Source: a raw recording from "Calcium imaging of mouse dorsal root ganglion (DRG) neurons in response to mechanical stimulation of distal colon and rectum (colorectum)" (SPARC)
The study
Mouse colorectum, spinal nerves and dorsal root ganglia (DRGs, T12 to S1) are kept alive together ex vivo in warm Krebs solution. The collection was made to map which DRG neurons respond to mechanical and chemical stimulation of the attached colorectum.

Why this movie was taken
It is one of many recordings, not chosen for what it shows. It films the L6 DRG of mouse 20201006 (saline group; sex and age not given) by widefield microscopy. The file name indicates graded colorectal distension (steps from 15 to 60 mmHg); onset times are not recorded. VGLUT2 sensory neurons express GCaMP6f, brighter when calcium rises; only a small share of a ganglion's neurons serve the colon. Left: fluorescence as deposited, reduced in size. Right: same field, aligned, showing each spot's rise over baseline relative to its surroundings (black none, white 8%), lightly smoothed in space and time; it hides field-wide changes, and movement, focus shifts or debris can light it up. One frame in 7 of 1225 was kept (175), so brief events can be missed. No time stamps (complete recordings in this series last about 30 to 35 s); scale unknown.

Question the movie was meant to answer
Do any neurons in this ganglion change calcium during colorectal distension, and if so which, when and how strongly?

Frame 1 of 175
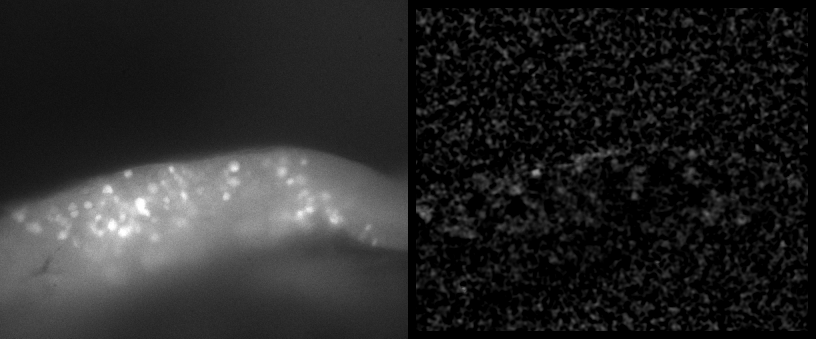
The L6 ganglion holds the cell bodies of sensory neurons whose pseudounipolar axons run one way to peripheral targets, here including the colorectum, and the other way to the spinal cord. When the gut wall stretches, mechanosensitive endings depolarise and fire. In DRG neurons generally, spikes also invade the soma through the stem axon and open voltage-gated calcium channels, so GCaMP6f brightens with firing and decays over a second or so. Graded distension asks which somata are wired to stretch-sensitive endings, and at what pressure they are recruited. Most neurons here probably serve skin, muscle or other viscera and should stay silent.

At the start the ganglion looks largely quiet. Dozens of VGLUT2-lineage somata are visible, in a dense group and a smaller one separated by a sparser stretch, probably crossed by axon bundles. Their unequal resting brightness mostly reflects reporter level, depth and focus, so a bright cell is not necessarily an active one. The relative-rise map is mostly noise. One soma at the capsule edge, beside the dense group, sits modestly above baseline; it could be finishing a spontaneous transient, but the faint streak farther along that edge suggests slight tissue movement, which could also explain it. Whether distension has begun is unknown.

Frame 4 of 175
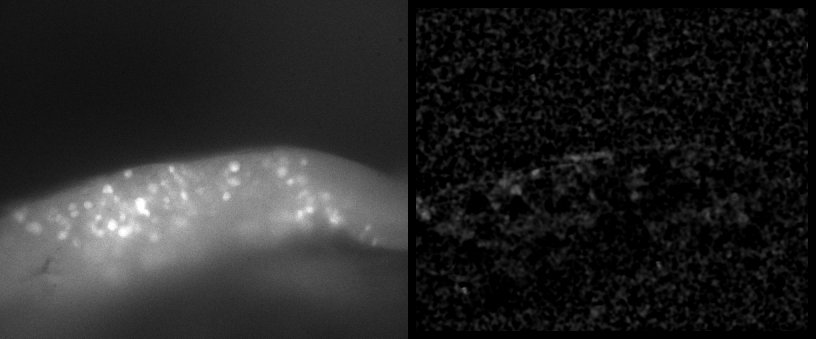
The ganglion stays quiet: no soma begins a new calcium rise over this interval, which probably lasts about half a second if this recording has the series' usual length. The capsule-edge neuron flagged at the start dims slightly but remains above baseline. A falling tail of that kind would suit GCaMP6f releasing calcium after a few spikes, as pumps and mitochondria clear it from the soma. The evidence is weak, though, because no onset was seen and the map's background noise falls too.

A second soma just deeper in the dense group holds a similar faint elevation without a clear rise or decay. The capsule streak persists and sharpens. A capsule has no VGLUT2 somata to fire in a line, so this favours a small tissue shift, which could also account for part of both cells' signals. Neither can yet be called a distension response, and the remaining neurons give no sign of recruitment.

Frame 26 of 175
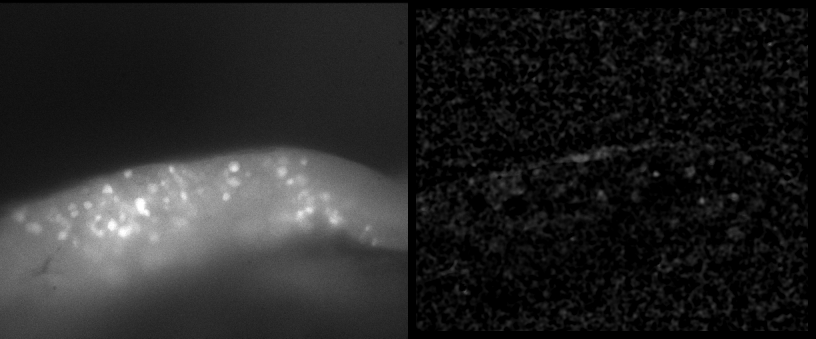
The ganglion is displaced rather than activated here: no soma shows a clear, isolated calcium rise over roughly four seconds. The capsule-edge neuron stays at about the same faint level for most of the interval, then drops abruptly at the end, as the whole field shifts by about a quarter of a soma's width and the capsule streak strengthens. That corrects my earlier suggestion of a falling tail: GCaMP6f in a soma that had stopped firing should have decayed smoothly within a second or two. The deeper neighbour's signal blurs into a diffuse patch, which also suits a change in position or focus better than firing.

With the shift, several faint points appear together in and near the smaller neuron group. Simultaneous recruitment of stretch-sensitive afferents could do this, but bright somata displaced against their own baseline would too. Distension is the likely source of the pull: in two other recordings of this ganglion under the same named stimulus, it moves in four plateaus of growing size, as rising pressure steps would produce. Pressure itself was not recorded. A real response should persist or grow in individual somata once the tissue settles.

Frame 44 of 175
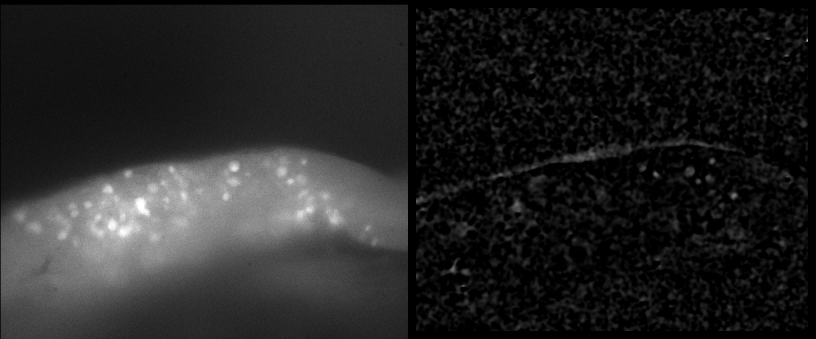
The ganglion stays displaced for a little over two seconds, moves most of the way back, then is pulled again at the end of the interval. The smaller group's faint points follow it: they stay lit through the first displacement, fade together as the tissue returns, and come back with the second shift as the capsule edge sharpens. Stretch-sensitive afferents firing in bursts could brighten in step, but firing would not make the capsule or a dark, non-neuronal mark on the tissue light up with them, as happens here. Shared displacement is the simpler explanation, so these points look even less like recruitment.

One soma within the dense group behaves differently. It starts to climb while the first displacement still holds and keeps climbing, to about 2-3% over baseline, while the tissue moves back and the points fade. Low-rate firing that slowly loads calcium therefore fits better than movement, and stretch of the colon could be driving it. The signal is still small and its surroundings shift, so it remains a candidate: a smooth GCaMP6f decay independent of the capsule would strengthen it.

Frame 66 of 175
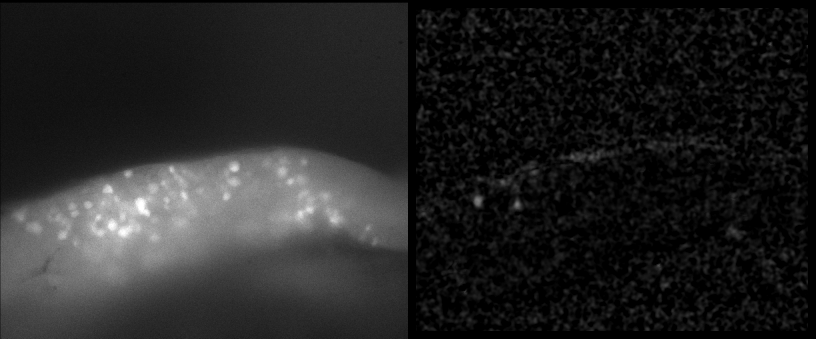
Two neurons in the dense group are now the best candidates for real calcium rises, because their signals outlast much of the displacement pattern. For most of this roughly four-second interval the ganglion is held displaced by nearly half a soma's width, with the capsule and smaller group's points lit together. The candidate soma from the last note dips, then strengthens over the second half to about 4% over baseline. A neighbour nearer the end of the group flickers faintly before standing out clearly in the current frame. By then the capsule streak has weakened and the smaller group's points and the non-neuronal mark have nearly vanished, because the tissue has moved most of the way back.

This displacement lasts about four seconds and falls within a couple of frames of the second plateau in two other recordings of this ganglion, so it probably marks the second pressure step. Low-rate firing of afferents under that stretch would fit, and so few active cells would suit a sparse colonic innervation, under 10% of L6 neurons (PMC6513768). Still, the second soma sharpens just as the tissue moves, so a change of focus could contribute. Both rises are small, and spontaneous firing remains possible.

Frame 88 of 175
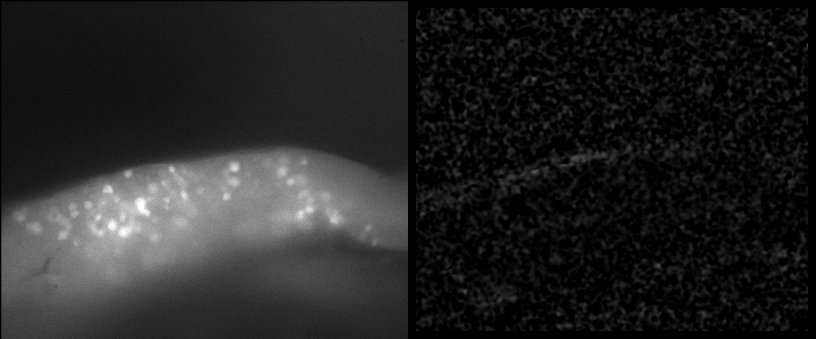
Both candidate neurons in the dense group return to baseline after the ganglion has moved back, and it then stays quiet for about three seconds. The soma deeper in the group is lost within roughly 0.7 seconds. The one nearer the group's end is dimmer but still visible at that point, and is gone about half a second later. A staggered fall over about a second suits GCaMP6f, which usually recovers within one to two seconds in DRG somata (PMC6513768), and modestly strengthens the case for firing, especially in the end neuron, whose signal outlasts the main movement.

Displacement is not excluded, because a little of it remains and the smaller group's last faint patch disappears during the same fall. The capsule-edge soma from the opening frames also reappears as the tissue returns, then holds without a transient, so its signal is tied to position. If the displacement marked a distension step, the stretch has just been released. The fall then shows firing that stopped with the stretch or soon after, and says nothing about whether these afferents adapt during a held one.

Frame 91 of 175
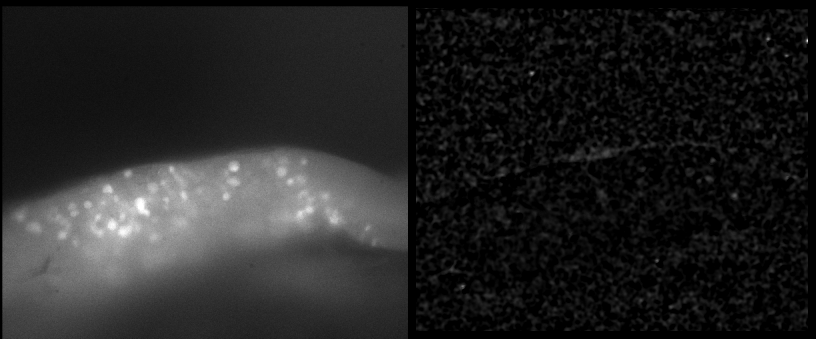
The ganglion is displaced again after about four seconds near its resting position, and no neuron shows a convincing calcium rise over this interval, probably about half a second. The tissue holds steady at first, then steps by roughly half a soma's width over the second half. The broad band along the capsule thins to a sharp line as the dark non-neuronal mark lights up, along with isolated points in the bath outside the ganglion. Those points cannot be somata; they are more likely camera or dust spots shifted by alignment.

One soma in the smaller group appears faintly at the end. A few spikes could load that much calcium, but it arrives with the displacement, as this group's points did before, so it is not evidence of recruitment. The two candidates in the dense group stay near baseline, so neither has clearly resumed firing. If this is a new distension step pulling on the attached nerves, as is likely, it has only just begun, too recently to judge whether afferents respond.

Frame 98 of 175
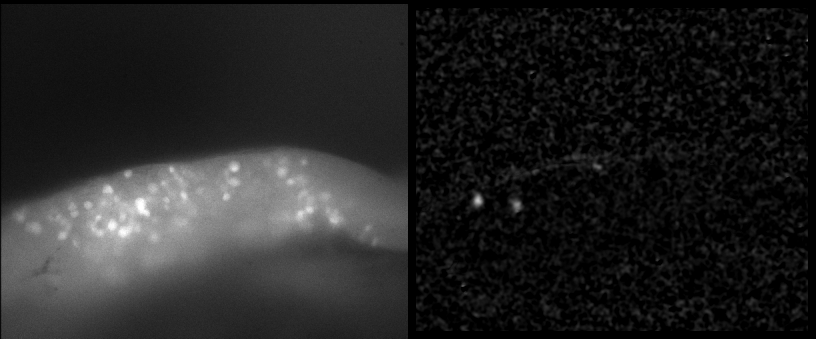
Three neurons now fire convincingly enough to load their somata with calcium, the clearest activity so far. Two are the dense group's earlier candidates, which makes their first, weaker rises more likely neural; the third is a smaller signal just inside the capsule. All three become visible within about 0.2 seconds of one another, roughly 0.4 seconds after the ganglion was displaced, and climb over the next half second or so, as expected if repeated spikes add calcium faster than pumps clear it. The end neuron reaches about 6% over baseline and the other two about 4-5%. The end neuron then stays strong and its deeper neighbour roughly holds, while the capsule-side soma is already fading.

The two dense-group signals survive as the tissue starts to move back and the capsule streak and non-neuronal mark weaken, so displacement alone explains them poorly. The capsule-side soma fades with that movement, so edge motion could contribute there. Near-synchronous onset just after a pull suggests a shared stimulus, plausibly stretch of the colon, though nerve traction or coincident spontaneous firing remains possible. Most other neurons stay silent.

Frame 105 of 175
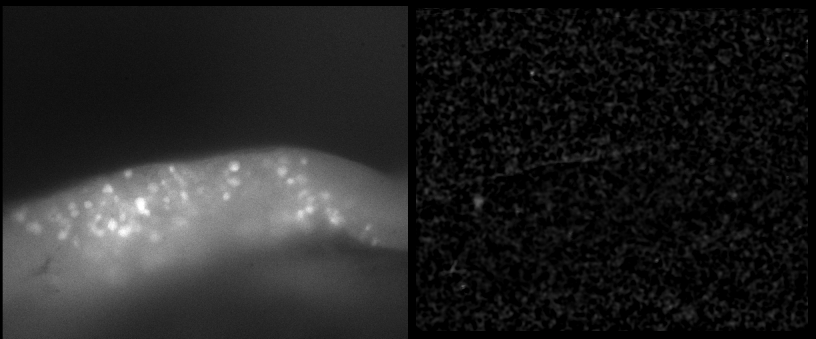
All three active neurons stop firing, or nearly so, and clear their calcium after the ganglion has begun to move back, giving the smooth decay earlier notes asked for. The capsule-side soma goes first, within about half a second. The two dense-group signals hold for roughly 0.4 seconds, then fall: the deeper soma is lost within about another half second, while the one near the group's end dims gradually and is still faintly above baseline. The smaller group's movement-related points had already vanished while these two stayed bright, and most of the fall precedes the latest shift, when the capsule streak sharpens and the non-neuronal mark lights up. Displacement therefore explains these signals poorly.

The deeper neuron also disappeared first in the earlier episode. The end neuron need not have fired longer: its larger rise would take more time to sink into the noise, though slower clearance or a few late spikes are possible. The burst lasted about as long as the displacement, so its brevity need not mean rapid adaptation; firing that ends when the pull eases would look the same. Spontaneous firing remains possible. No other neuron joins in.

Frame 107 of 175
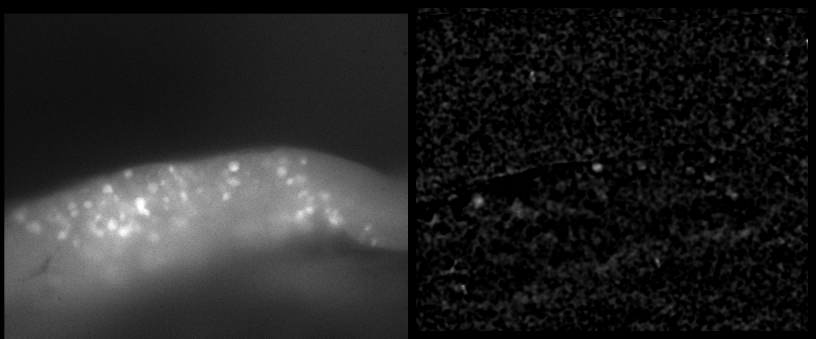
The neuron just inside the capsule, which joined the previous burst weakly, shows a fresh and faster calcium rise, and the end neuron's decay has stalled. The capsule-side soma is barely distinguishable about 0.2 seconds ago, then stands out as a compact, cell-sized spot at about 4-5% over baseline, a speed that suits a short burst of spikes opening somatic calcium channels. The end neuron brightens slightly instead of continuing to fall, and a diffuse patch returns near the deeper neuron. The same three neurons are probably firing again.

The trigger may be a new pull: the ganglion has just been displaced by more than a soma's width, the largest movement so far and probably another distension step. Displacement is also the serious alternative. A dark strip opens beneath the sharpened capsule, and the non-neuronal mark and the smaller group's faint points light up together. The capsule-side soma appears mostly after that first step and is stronger than those points, which favours firing, but edge cells are sensitive to small movement. Further growth while the tissue holds still would make recruitment more plausible.

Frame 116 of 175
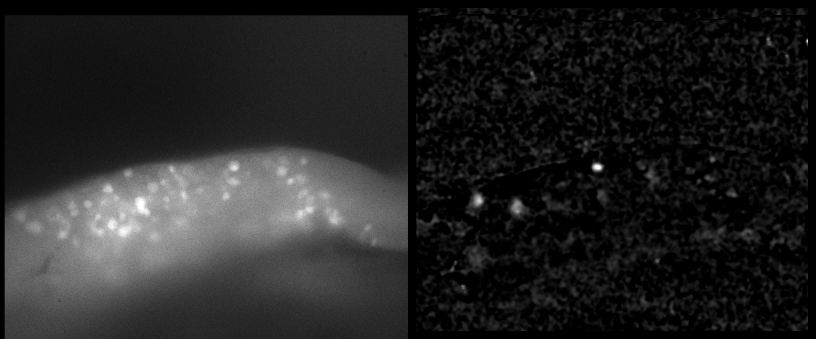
Three neurons are loaded with calcium together for the second time, and more strongly than before. The soma inside the capsule passes the growth test: it reaches the top of the map's range within about 0.4 seconds and stays there for over a second. A fast burst opening somatic calcium channels would do this. The plateau suggests continued firing, although a large transient clipped at the ceiling could look the same. The end neuron climbs gradually, and the deeper neuron stays diffuse for about the first 0.8 seconds before brightening into a distinct soma, so both have resumed firing. A faint patch also starts to form in the sparser stretch between the groups.

The ganglion meanwhile holds its large displacement almost unchanged, and the non-neuronal mark and smaller group's points stay about as bright. Signals that grow at different rates while the tissue is still are poorly explained by displacement. A held stretch would fit. All three also fired during the previous, smaller pull, so their staggered rises need not reflect different thresholds. A blurred patch deeper in the dense group emerges late; it may be an out-of-focus neuron. Most other somata stay silent.

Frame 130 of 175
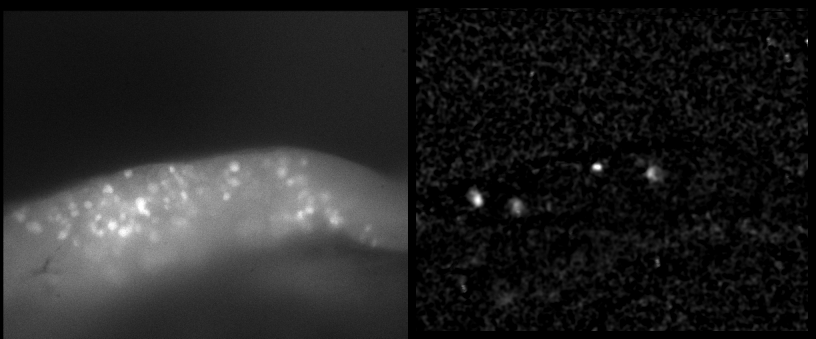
Four neurons now carry raised calcium together, and three have held it for about four and a half seconds, since the large displacement began. GCaMP6f would fade sooner after a single short burst, so they are probably still firing. The capsule-side soma dims by about half midway through and recovers within roughly 0.4 seconds, which suggests a brief pause followed by renewed spikes, though a focus shift could contribute. The end neuron strengthens early and stays high, while the deeper neuron holds a weaker level.

A fourth soma, in the sparser stretch between the groups, strengthens gradually from a faint patch and becomes distinct at the end. Just then the tissue moves nearly halfway back, and the capsule streak and the smaller group's points vanish while all four somata remain, the strongest evidence yet against displacement. The displacement lasted about as long as the 5-second pressure steps published for this preparation (PMC6513768) and began and ended with the fourth plateau in two other recordings of this ganglion. Slowly adapting afferents under held stretch therefore fit better than brief bursts, and the late joiner may have a higher threshold. The blurred deep patch I took for a possible neuron came and went, so I withdraw it.

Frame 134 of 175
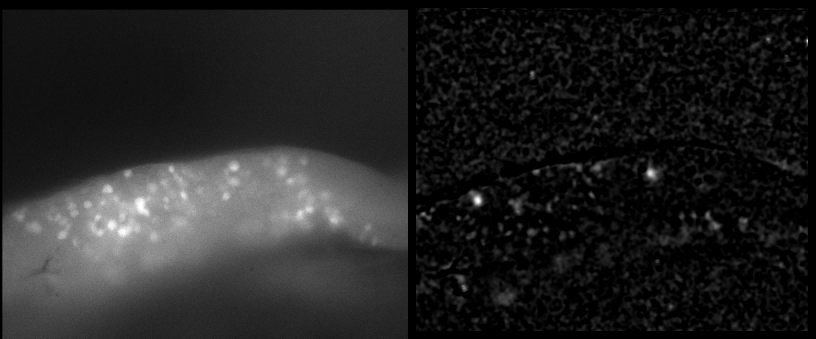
The four active neurons stop behaving as a group over roughly 0.7 seconds, just after the ganglion has moved partly back. The soma inside the capsule falls stepwise from near the map's ceiling to a faint spot, and the deeper neuron in the dense group fades more gradually to a weak patch. Pumps and mitochondria clearing calcium after firing slows or stops would produce falls at about this speed. The end neuron stays strong, dimming only slightly at the end, while the soma in the sparser stretch holds and may brighten a little, so both are probably still firing.

If the return marks the end of a distension step, the first pair behave like afferents that stop when the wall relaxes, and the second pair like ones that go on firing after release. Pressure was not recorded, so that stays an inference. The tissue also sits in a new position, which lights the capsule and many faint points. Displacement may therefore exaggerate the capsule-side fall, especially as that soma dipped and recovered before; whether it recovers again in steadier tissue will be informative. No new neuron is convincingly recruited.

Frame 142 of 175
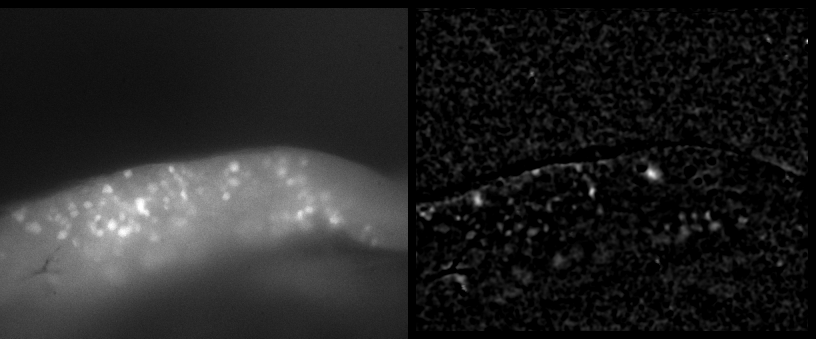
The group that fired during the large displacement keeps narrowing over roughly 1.5 seconds after the tissue moved back. The deeper neuron is lost within about half a second, and the capsule-side soma sinks into the edge signal without recovering. The end neuron declines more gradually and remains visible, perhaps because its firing is tapering while pumps clear calcium. The soma in the sparser stretch stays bright and even gains a little, so it probably still fires although the stretch has apparently been released.

A fifth soma, at the dense group's edge beside the sparser stretch, appears from a faint streak about halfway through and strengthens to the end. It starts more than a second after the tissue moved back, so it is late for a response to the onset of stretch; a delayed or release-linked discharge is possible. The ganglion sits almost still in the plane as it rises, which weakens displacement as the cause, although a slow change of focus could contribute: the smaller group's points stay lit, and a bright resting soma next to the sparse-stretch neuron darkens without changing place. The capsule-side neuron shows no recovery in this steadier tissue.

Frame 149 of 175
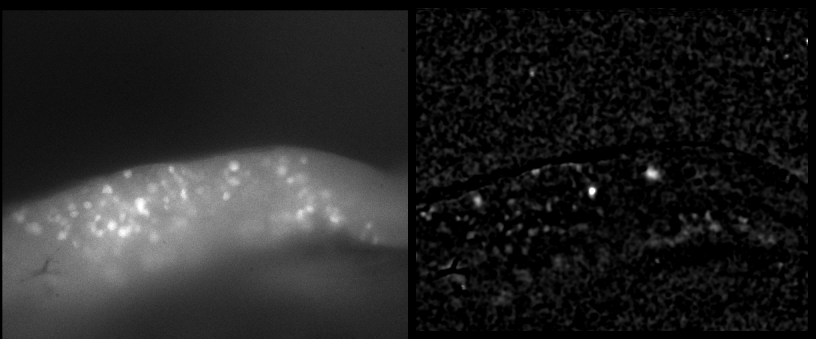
The fifth neuron, at the dense group's edge beside the sparser stretch, now looks truly recruited. Its soma strengthens over roughly 0.9 seconds from a small spot on a faint streak to a compact, round signal at the map's ceiling, then holds to the end. A climb at this pace suits repeated spikes loading calcium faster than pumps remove it. The streak beside it and the capsule weaken as it grows, and the ganglion hardly moves until late in the interval, so my earlier doubt is much reduced.

The sparse-stretch neuron stays strong, dimming only slightly late on, so firing probably continues. The end neuron holds a lower level before fading a little, as if its firing were tapering. The capsule-side neuron shows no clear recovery and the deeper one stays silent. Activity is thus passing from earlier to later recruits, but it does so more than two seconds after the large displacement eased, with no new pull before the fifth neuron rose. A rising pressure step therefore explains it poorly; afterdischarge, slow relaxation or contraction of the gut wall, or spontaneous firing are all possible. The smaller group's band of signal spreads with a late shift and is not convincing firing.

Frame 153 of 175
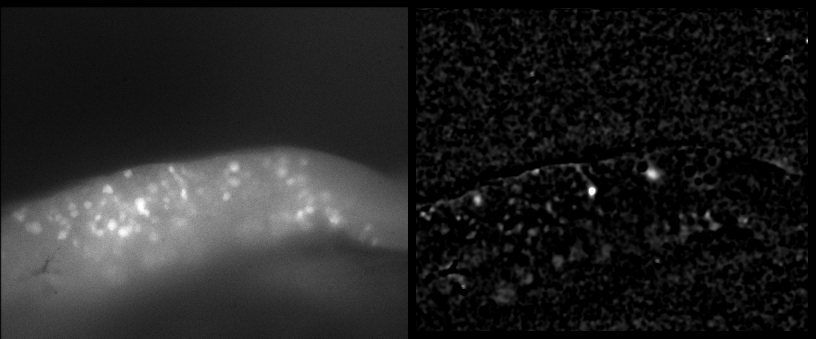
The two latest recruits keep their calcium raised over roughly 0.7 seconds, so both are probably still firing. The fifth neuron, at the dense group's edge, stays at the map's ceiling, and the sparse-stretch neuron remains strong. A short burst would have begun to fade, although clipping could hide a small decline in the fifth cell. The end neuron stays faintly visible, so its decline has at least paused, perhaps through low-rate firing. The capsule-side and deeper neurons do not recover, and no new cell joins.

The ganglion meanwhile shifts again: the capsule sharpens and the streak beside the fifth neuron returns while that soma barely changes, which argues that the streak, but not the soma's signal, follows movement. Several resting somata in the upper part of the smaller group turn into dark discs together. Such a shared drop is more likely defocus or displacement than falling calcium. That group's lower band thins early, further weakening any case for firing there.

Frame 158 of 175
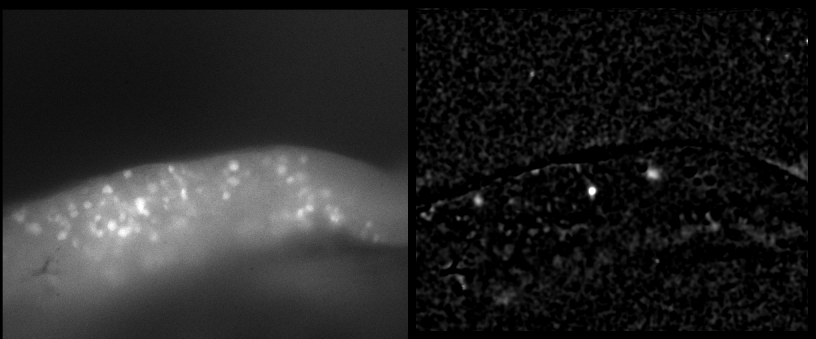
The two late recruits still hold raised calcium for almost another second, so continued firing remains the simplest explanation. The fifth neuron stays at the map's ceiling even as the capsule line and its adjoining streak fade late on, which again separates its signal from movement. The end neuron keeps a modest, steady level rather than clearing to baseline, as low-rate firing would maintain. The capsule-side and deeper neurons do not recover, and no new neuron is recruited.

The sparse-stretch neuron dims only slightly. The persistent dark disc beside it is a neighbouring bright resting soma that has dimmed by a few per cent without changing place, probably because it is slightly out of focus. The active soma is a separate, fainter cell about one soma's width away, so its rise is not the bright neighbour displaced. Other bright somata in the smaller group show similar dark discs without partners, as shared defocus would produce. The ganglion is still moving: its outer border lights up beyond the smaller group, and a diffuse band reappears along its lower margin, neither of which looks like cellular firing.

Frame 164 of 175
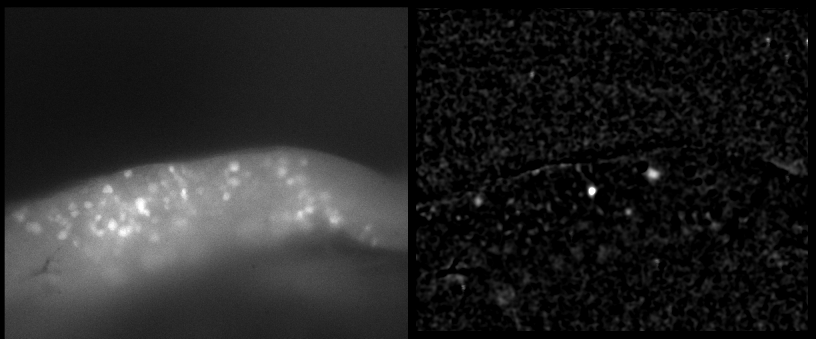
The two late recruits keep their calcium raised for roughly another 1.1 seconds while the tissue comes back toward its earlier focus. The smaller group's dark discs and lower points fade together by the end although the ganglion still jitters in the plane without a net return, so easing defocus is the likelier reason. The sparse-stretch neuron barely changes meanwhile, so its rise looks clearly neural; the dark disc beside it is a bright neighbour that stays dimmed. The fifth neuron stays at the map's ceiling. Continued spiking probably balances calcium clearance in both, although the large displacement eased several seconds ago, so a held stretch is no longer an obvious driver. The end neuron weakens slightly but is not lost.

A sixth, much fainter spot emerges over the last second or so, deeper in the tissue between the two bright neurons, reaching about 3-4% over baseline. It grows while the displacement signals fade and stands out from the tissue around it, which favours a small calcium rise, perhaps in an out-of-focus soma. No distinct cell body is resolved there, so it is only a candidate.

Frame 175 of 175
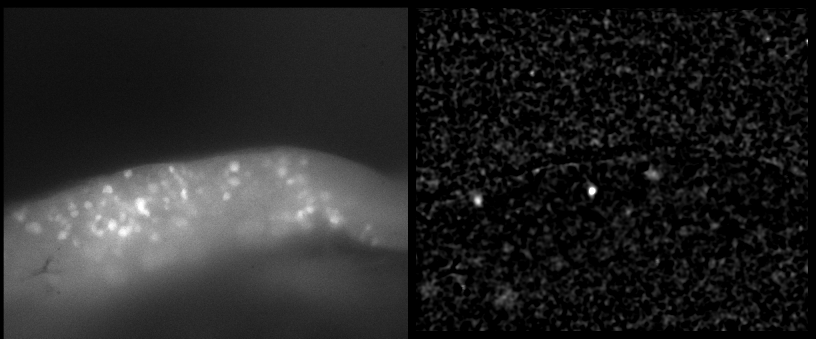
The active neurons trade places again over the last two seconds or so. The end neuron resumes firing instead of fading out: its soma brightens from a modest spot to a strong, compact signal, while the smaller group's movement-related points show no matching rise. The sparse-stretch neuron declines gradually, more slowly than GCaMP6f should clear after an abrupt stop, so its firing is probably tapering. The fifth neuron stays at the map's ceiling. The sixth candidate also persists to the end at roughly 3-4% over baseline, harder to see only as the map grows noisier, so a weak calcium rise in an out-of-focus neuron is likely, though no cell body is resolved.

Overall, five of dozens of somata gave reasonably convincing calcium rises, up to or beyond 8% over baseline, mostly in the second half, with a weaker sixth. Three (end, deeper and capsule-side) rose with displacements of the ganglion that probably mark distension steps. The sparse-stretch neuron began during the largest and outlasted it, and the fifth and sixth began after it. Sparse, partly sustained activity fits a few colonic afferents, but pressure was not recorded, and nerve traction or spontaneous firing cannot be excluded, least of all for the late activity.

